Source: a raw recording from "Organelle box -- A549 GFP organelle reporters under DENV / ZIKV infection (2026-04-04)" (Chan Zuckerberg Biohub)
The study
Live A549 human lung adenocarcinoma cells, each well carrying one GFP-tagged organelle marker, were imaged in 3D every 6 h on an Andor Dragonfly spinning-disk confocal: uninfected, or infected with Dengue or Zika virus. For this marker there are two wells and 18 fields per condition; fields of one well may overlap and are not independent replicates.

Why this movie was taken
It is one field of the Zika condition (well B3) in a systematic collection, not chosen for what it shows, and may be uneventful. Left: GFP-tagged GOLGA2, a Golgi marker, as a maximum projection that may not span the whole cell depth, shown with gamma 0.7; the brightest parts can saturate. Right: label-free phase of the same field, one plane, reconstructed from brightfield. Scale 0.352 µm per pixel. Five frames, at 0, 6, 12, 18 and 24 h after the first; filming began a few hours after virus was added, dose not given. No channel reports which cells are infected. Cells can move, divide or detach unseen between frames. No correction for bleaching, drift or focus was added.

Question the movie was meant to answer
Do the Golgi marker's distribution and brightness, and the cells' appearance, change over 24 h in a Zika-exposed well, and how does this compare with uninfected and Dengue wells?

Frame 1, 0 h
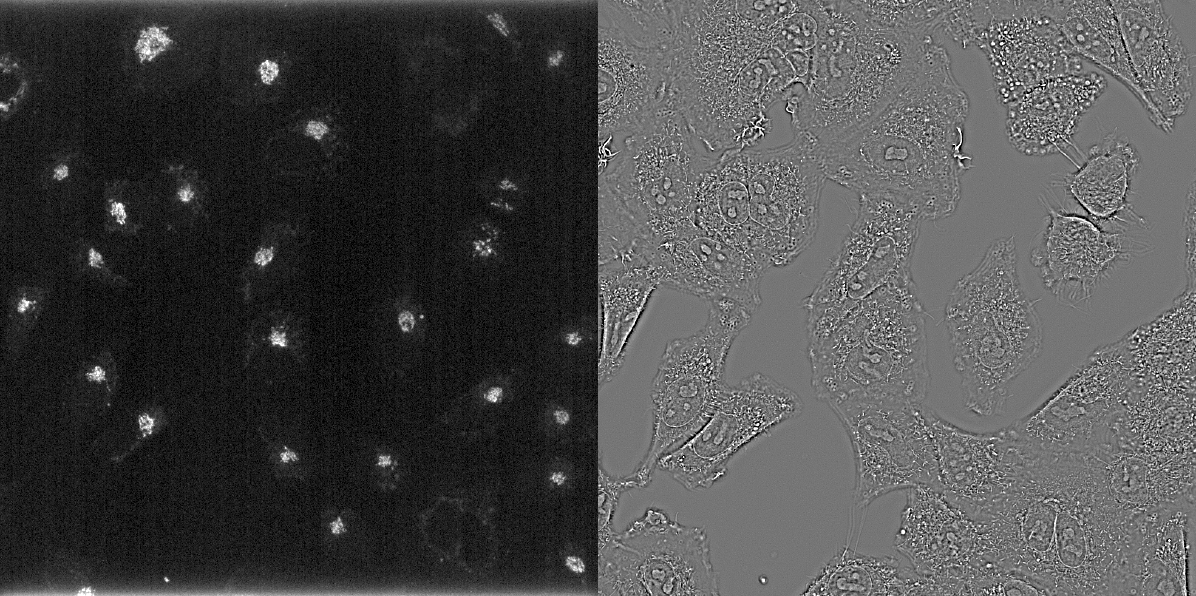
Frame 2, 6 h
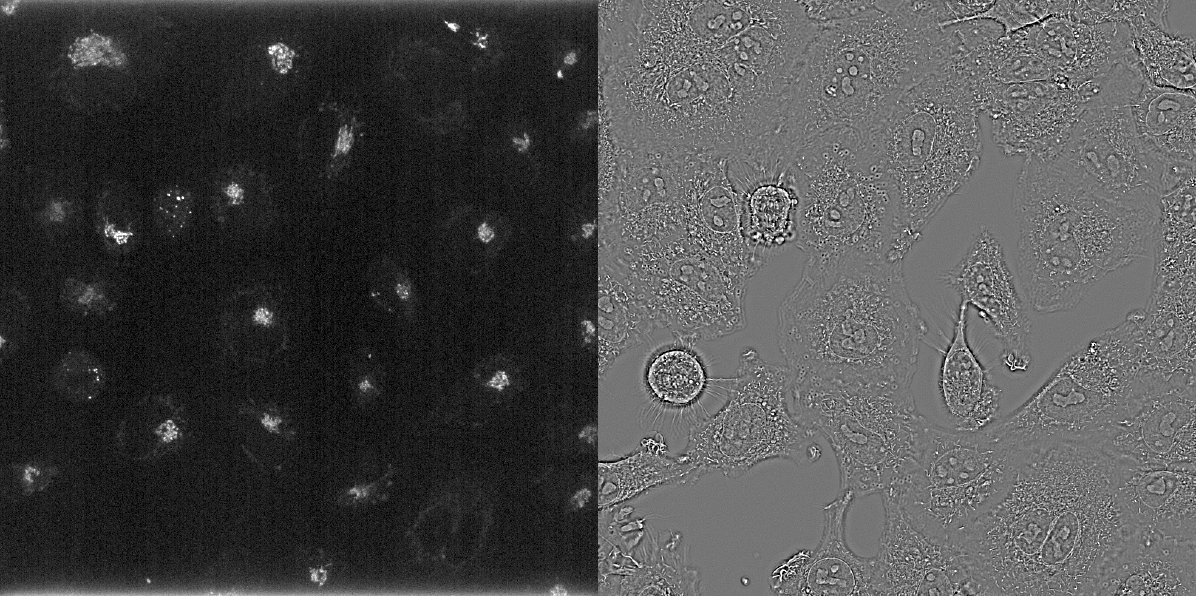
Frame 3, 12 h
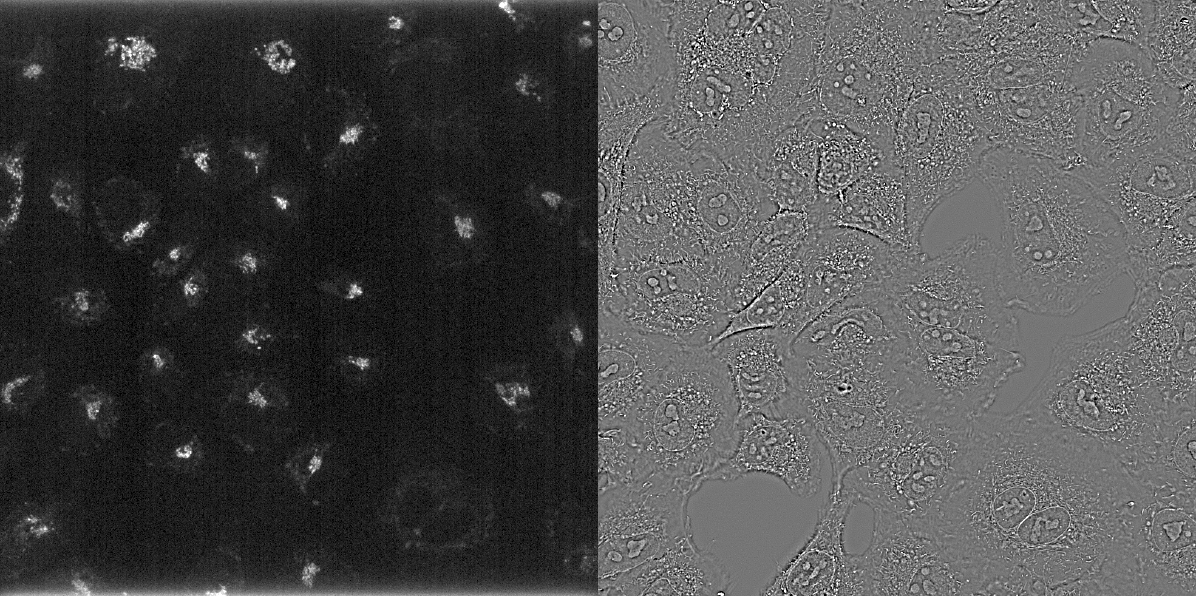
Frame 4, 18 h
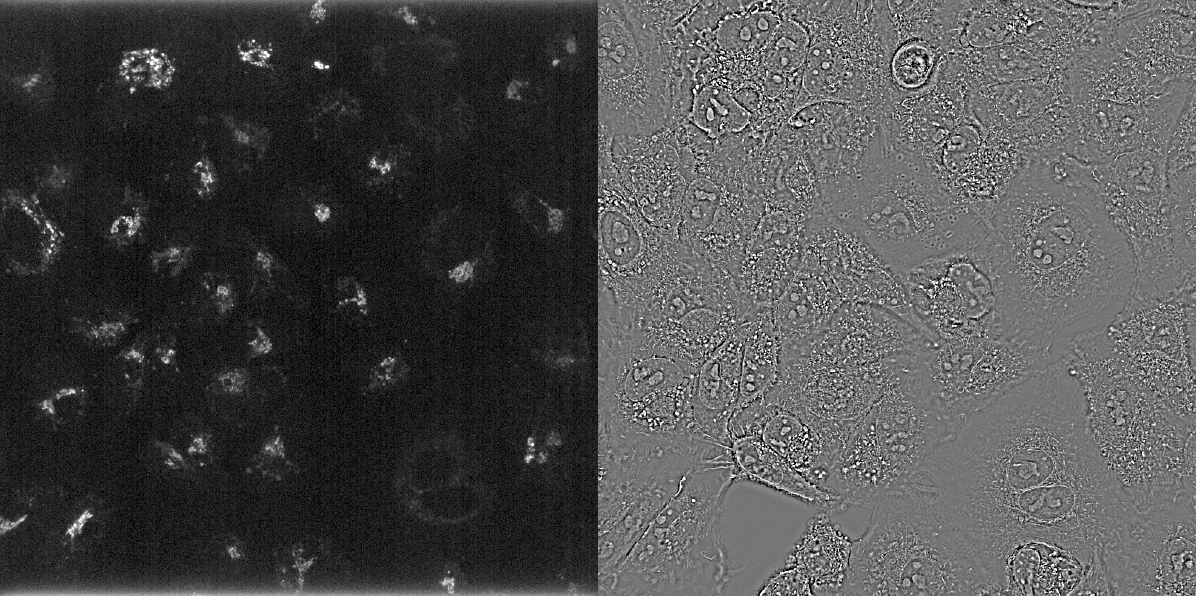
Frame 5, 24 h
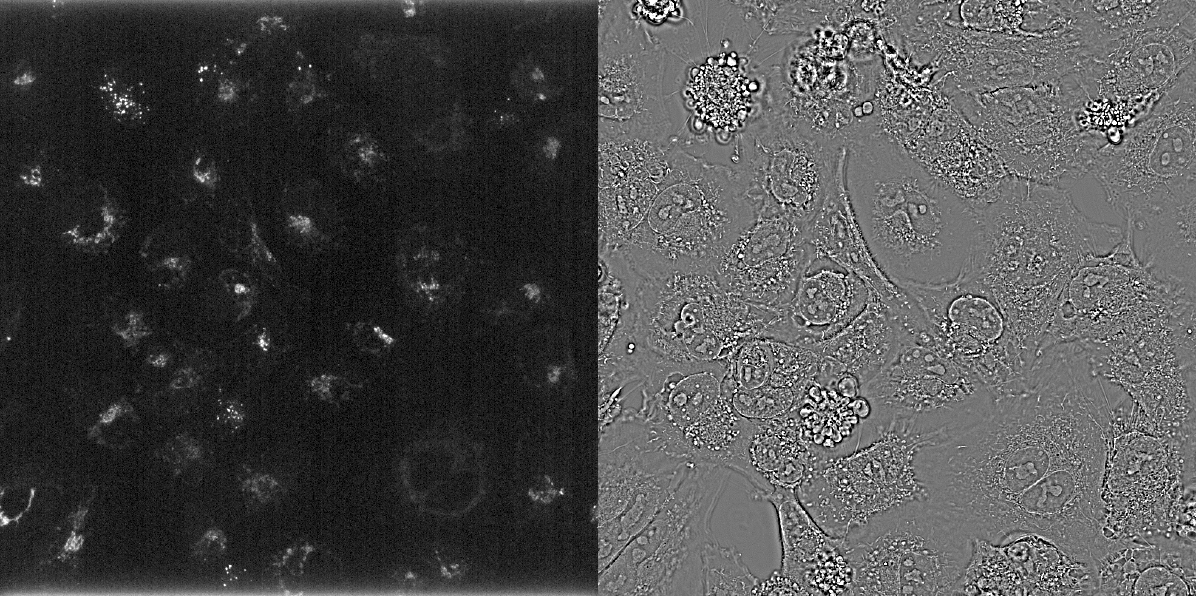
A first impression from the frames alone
Golgi ribbons loosen across many cells at 18 h while staying beside the nucleus and keeping total marker. Seen: GOLGA2 clusters that were dense at 0-12 h become patchy and gapped at 18 h, without moving away from the nucleus. My notes record a fall in outline filling from about 0.85 to two thirds, with no fall in total signal until after 18 h. Known: microtubule loss scatters Golgi stacks widely, and mitosis disperses them as spots, so this pattern fits neither well. Inference: links between stacks may fail while dynein positioning survives, or something may push the ribbon apart from within. The compared Dengue fields loosened too, so this may be a shared flavivirus or stress response rather than a Zika signature.

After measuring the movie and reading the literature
Golgi loosens beside nucleus in Zika and Dengue wells
By 18 hours of filming, 48 of 99 Golgi clusters in four Zika- or Dengue-exposed fields had a gapped or open outline, against 12 of 63 in two uninfected fields, mostly without scattering through the cell; published work on fixed Zika-infected cells already shows this kind of change.

In uninfected A549 cells the Golgi marker mostly forms a compact knot beside the nucleus. In this Zika-exposed field many knots become gapped clusters or arcs by 18 h. Merging clusters that had been split, 18 of 30 have a loosely filled outline at 18 h, against 2 of 21 at the start. Across four infected fields the 18 h count is 48 of 99; across two uninfected fields it is 12 of 63. The loosening is common, not universal, and loosened clusters also occur without virus; at the start uninfected fields had more of them (9 of 36 against 8 of 69).

Two parts of the first observation fail. Signal per Golgi is not kept: it falls to about two thirds by 18 h, as in uninfected wells; a steady field total reflects more cells. And the change is not strongest in the crowded left and centre.

Could the imaging have made it? Dimming does not lower filling and blur raises it. Thresholds from 0.25 to 0.5 of the peak agree, but a fixed brightness threshold separates conditions poorly, so the finding concerns the texture and outline of each Golgi relative to its own brightness. A maximum projection flattens gaps rather than creating them in a given structure, but one that misses part of a thicker cell could open gaps; that depth effect cannot be tested here. Restricting to flat cells leaves 36 of 70 against 9 of 60.

Position is retained in the sense that could be checked: of 21 distinct loosened cells in the main movie roughly 14 abut a visible nucleus by eye, about 7 are unclear and none is clearly away. Signal beyond 7 µm rises to only 0.10.

The cause is not tested, because no viral, microtubule or continuity marker exists. The likeliest reading is the known rearrangement of the Golgi onto the juxtanuclear viral compartment, seen with GM130 in fixed Zika-infected astrocytoma cells by 24 h (PMC8699624; PMC13517270). A Golgi stress response to both viruses (PMC8648732) could contribute, and dying cells account for some, including the giant top-left Golgi. Loss of links between stacks cannot be told at this resolution.

What is left as new is small: live counts every six hours in A549 cells, and Dengue loosening on a similar schedule in one field (11 of 26), whereas the published Dengue compartment matures later. Three infected and two uninfected wells were sampled, too few for a well-level test. I rate it a real, infection-associated, already known kind of change.

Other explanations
1. Golgi stress or secretory overload without a displacing compartment (PMC8648732), about 20%. For: both viruses. Against: published staining is diffuse through the cytoplasm at 48 h; here far signal is at most 0.11. May coexist with the best explanation.
2. Early apoptosis or toxicity as the main cause, about 12%. For: dying cells are common by 24 h; the top-left giant Golgi opens at 18 h in a cell that looks dead at 24 h. Against: flat cells alone, 36 of 70 vs 9 of 60 at 18 h. 24 h flat numbers are small (6 of 12 in main).
3. Projection depth, focus, bleaching, crowding, about 4%. Dimming and blur do not mimic it; no correlation with crowding; the projection's depth range cannot be tested.
4. Well position or culture difference, about 3%. All three infected wells agree and both uninfected agree, but wells are few.
5. Mitosis, about 1%: scattered-spot cells occur in uninfected fields too and are too few.

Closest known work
Nearest: PMC8699624 (opened, passages). Zika, SNB19 cells, fixed at 24 h: GM130 goes to a more dispersed structure at the viroplasm surface and/or core (its Fig. 3g' caption describes this); Dengue forms similar viroplasms, mature at 48 h. Same: marker, virus, juxtanuclear loosening, time scale. Differs: cell line, fixed, viral co-stain. Left as new: live A549 counts every 6 h, and Dengue loosening on a similar schedule (one field).
PMC13517270 (opened, passages): same Golgi change in Zika-infected SNB-19 cells, and with NS3 alone.
PMC8648732 (opened, passages): Dengue and Zika expand or fragment GM130 in BHK-21, Vero and mosquito cells at 48 h; described as diffuse.
PMC7925091 (opened, passages): Golgi fragmentation in Zika-infected U937 macrophages, independent of NLRP3.
PMC8435300 (opened, opening passages): Golgi barely visible by electron microscopy in Zika-infected glioblastoma cells.

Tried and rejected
Fixed-threshold filling: poor separation, uninfected B4 close to infected at 18 h. Areas holding 50% or 80% of signal: no clear separation. Radius of gyration: 9.0 to 11.0 px in main, weak elsewhere. Crowding: no correlation. Unmerged segmentation double-counted some large Golgi and was replaced. A check printed nothing; redone as checks. Dimming and blur did not reproduce the effect. Certain single-cell tracking is not possible at 6 h spacing; position matching is approximate. Nuclear edges were not segmented; adjacency was judged by eye, not blind.

